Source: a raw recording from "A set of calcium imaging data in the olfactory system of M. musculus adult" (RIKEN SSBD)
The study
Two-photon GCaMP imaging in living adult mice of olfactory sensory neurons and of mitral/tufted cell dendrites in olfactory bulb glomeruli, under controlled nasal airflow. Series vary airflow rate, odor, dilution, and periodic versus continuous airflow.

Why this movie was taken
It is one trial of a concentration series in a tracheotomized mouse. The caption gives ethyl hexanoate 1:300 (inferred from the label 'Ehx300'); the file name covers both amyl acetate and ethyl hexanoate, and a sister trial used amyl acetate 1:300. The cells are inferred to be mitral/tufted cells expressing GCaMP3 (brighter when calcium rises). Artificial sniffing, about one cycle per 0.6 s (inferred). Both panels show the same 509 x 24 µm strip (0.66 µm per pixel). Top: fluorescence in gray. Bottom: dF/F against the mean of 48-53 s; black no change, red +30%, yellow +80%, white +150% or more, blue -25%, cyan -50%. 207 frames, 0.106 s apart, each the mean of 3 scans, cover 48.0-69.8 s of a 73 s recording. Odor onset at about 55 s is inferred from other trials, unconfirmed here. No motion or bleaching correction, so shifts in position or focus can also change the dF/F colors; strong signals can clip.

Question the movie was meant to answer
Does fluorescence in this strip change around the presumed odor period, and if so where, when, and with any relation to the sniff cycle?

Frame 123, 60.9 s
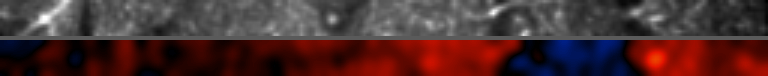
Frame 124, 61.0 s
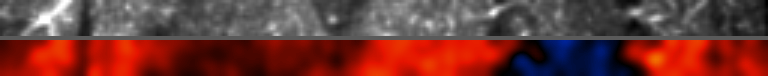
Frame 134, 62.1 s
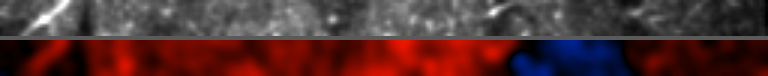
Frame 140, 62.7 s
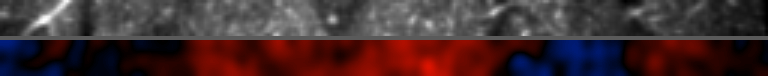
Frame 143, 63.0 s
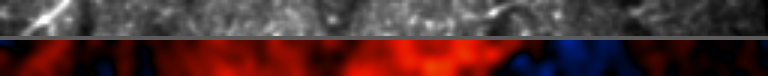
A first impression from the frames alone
Several glomerular territories burst together near 61 s, including near-end dendrites that were suppressed at presumed odor onset. Seen: the far end jumps at 60.8-60.9 s and the near end follows about 0.1 s later, averaging about 48% above baseline at 61.2 s. The burst is the largest event of the trial and exceeds anything these territories did from 55 to 60.8 s. The near end falls back within about a second. Known: offset responses occur in juxtaglomerular cells and some glomerular regions. Inference: release from inhibition, a falling odor concentration that passes through an excitatory range, or a flow or pressure transient from valve switching that excites mechanosensitive sensory axons. The valve idea is attractive because the near end also has the strongest airflow rhythm, and it would make the burst a mechanical rather than an odor response.

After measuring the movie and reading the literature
Smell-output zones flare together as odor probably ends
In a mouse smelling one odor, most of an imaged strip of the smell center's output-cell dendrites brightened together for about one second at 61 s, and the left part of the strip did so more weakly at the same moment with a second odor, so the flare probably follows the odor being switched off, although the switch time was not recorded.

What cannot be tested comes first: there is no valve, flow or odor trace, no blank trial, no change of odor duration and only one comparison trial. The flare is seen; its link to odor offset is inferred, and its mechanism is untested.

In the ethyl hexanoate trial 37 of 38 bins peak higher at 60.8-62.1 s than in the whole presumed odor period, and 32 of 38 higher than in every frame outside the event. Six of eight regions clearly burst, by 60-94%. The central gap barely exceeds its odor response and x515-620 only returns to baseline. The near end is mostly down within a second. The image does not jump sideways: slow drift was under way before. A sharpness proxy shows no step in the gap but rises in x515-620, so a focus shift is unlikely rather than excluded. Averaging of three scans can blur but not create the step; clipping makes the near end an underestimate.

Two parts of the first story fail. Near-end suppression had ended about four seconds earlier, and the far-end lead of one frame resembles that in the ordinary airflow rhythm.

The amyl acetate trial gives partial support. All 15 near-half bins exceed their odor-period maximum around 61 s, with the same profile (rho 0.925; 0 of 29 shifted or reflected profiles as good) and half-rise near 60.98 s. But only 6 of 15 exceed every other frame, and two regions have slightly larger peaks at 65.35 and 67.78 s. The far end does not clearly repeat and the middle cannot be judged. An odor-driven territory starts to collapse over the same second. A shared event at about 61 s, most simply odor offset, is likely (85%).

The event sits on a regular sniff without changing sniff frequency or phase. Its size seemed to follow the pre-odor rhythm (rho 0.76), but with a second measure the link was 0.52 and 7 of 75 null profiles did as well, so I treat it as suggestive. Disinhibition fits the damped rhythm during odor; against it, the longest-suppressed territory did not overshoot. A valve pulse fits the shared profile; against it, the presumed onset gave no flare. I lean to a neural offset response (45%) over a flow transient (35%).

Offset responses are known in mitral/tufted glomeruli, the nearest case, and in juxtaglomerular cells. The record reports none; the probable source paper could not be opened and may show these traces. What is left as new is a brief, sniff-timed, near-synchronous form, in one trial with one partial repeat.

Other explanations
1. Valve, flow or pressure transient (about 35%). For: same time and same near-half profile with two odors; near end and far end were not suppressed just before the burst in main. Against: the presumed onset switch gave a dip, no flare; no sniff phase reset was seen; unequal peaks (+74 vs +29%), though the jump from late-odor level is closer (75 vs 55 points). Untestable without a flow record.

2. Release from inhibition or rebound (within the 45%). For: rhythm damped during odor in several regions (x95-180 8.0 to 3.2 points in main, 8.4 to 2.1 with amyl acetate; far end 8.4 to 2.3 in main); amyl acetate near end suppressed until the step. Against: in main the longest-suppressed territory, x515-620, does not overshoot; the near end had recovered about 4 s earlier and its rhythm was hardly damped (11.3 to 9.5); prior level does not predict burst size (rho -0.10).

3. Falling concentration crossing an excitatory range (about 10%). For: x365-500 rose slowly through the odor period. Against: step within about 0.1 s in several territories, and with two different odors.

4. Motion, focus, brightness, averaging or clipping (about 4%). Three-scan averaging and smoothing can only blur the event; baseline scaling cannot create a step; the strip excerpt hides tissue above and below. A z shift is not fully excluded.

5. Chance coincidence of spontaneous events (about 5%). For: amyl acetate shows similar peaks at 65.35 and 67.78 s in single regions. Against: matching time and profile at 61 s (0 of 29).

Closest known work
NEAREST: PMC13066794 (opened, passages): mouse mitral/tufted glomerular dendrites, 5 s odors, OFF responses anticorrelated with ON responses, rebound after suppression mentioned. Same: compartment and offset-timed excitation of glomeruli weakly driven or suppressed by odor. Differs: no artificial sniffing reported in the passages read, and persistent OFF states. Left as new: only the brief, sniff-timed, near-synchronous form in one trial with a partial repeat.

PMC3578271 (opened, passages): juxtaglomerular cells give transient OFF responses that track odor duration. Differs: interneuron cell bodies; it has the duration test missing here.

PMC13116878 (opened, passages): cites Iwata 2017 for airflow responses in about 50% of glomeruli at axon level and about 80% via mitral dendrites. Differs: not about offset.

PMC11908152 and PMC8059884 (opened, passages): suppression, nonmonotonic responses, glutamate dynamics; no matching burst in passages read.

PMC12506969 (abstract only): airflow detection by the olfactory system; a lead for the valve reading.

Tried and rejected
- Lateral motion: drift only, no step.
- Repeated or spliced frames: none.
- Uniform light change: regions differ.
- Sniff phase reset: not seen.
- Far-to-near wave as special: a similar lead exists in the ordinary rhythm, though the bin test in main was not significant.
- Rhythm amplitude as a firm predictor of burst size: dropped to suggestive (7 of 75 null profiles as good).
- Resting brightness as explanation: rho -0.42 in main, -0.14 in other.
- Prior suppression as explanation in main: rho -0.10. The -0.95 in the amyl acetate trial is trivial, since excited regions fall.
- 'Largest event of the trial' in the amyl acetate near half: rejected; only 6 of 15 bins.
- Whole-frame registration failed in some amyl acetate frames, so motion there is unverified.

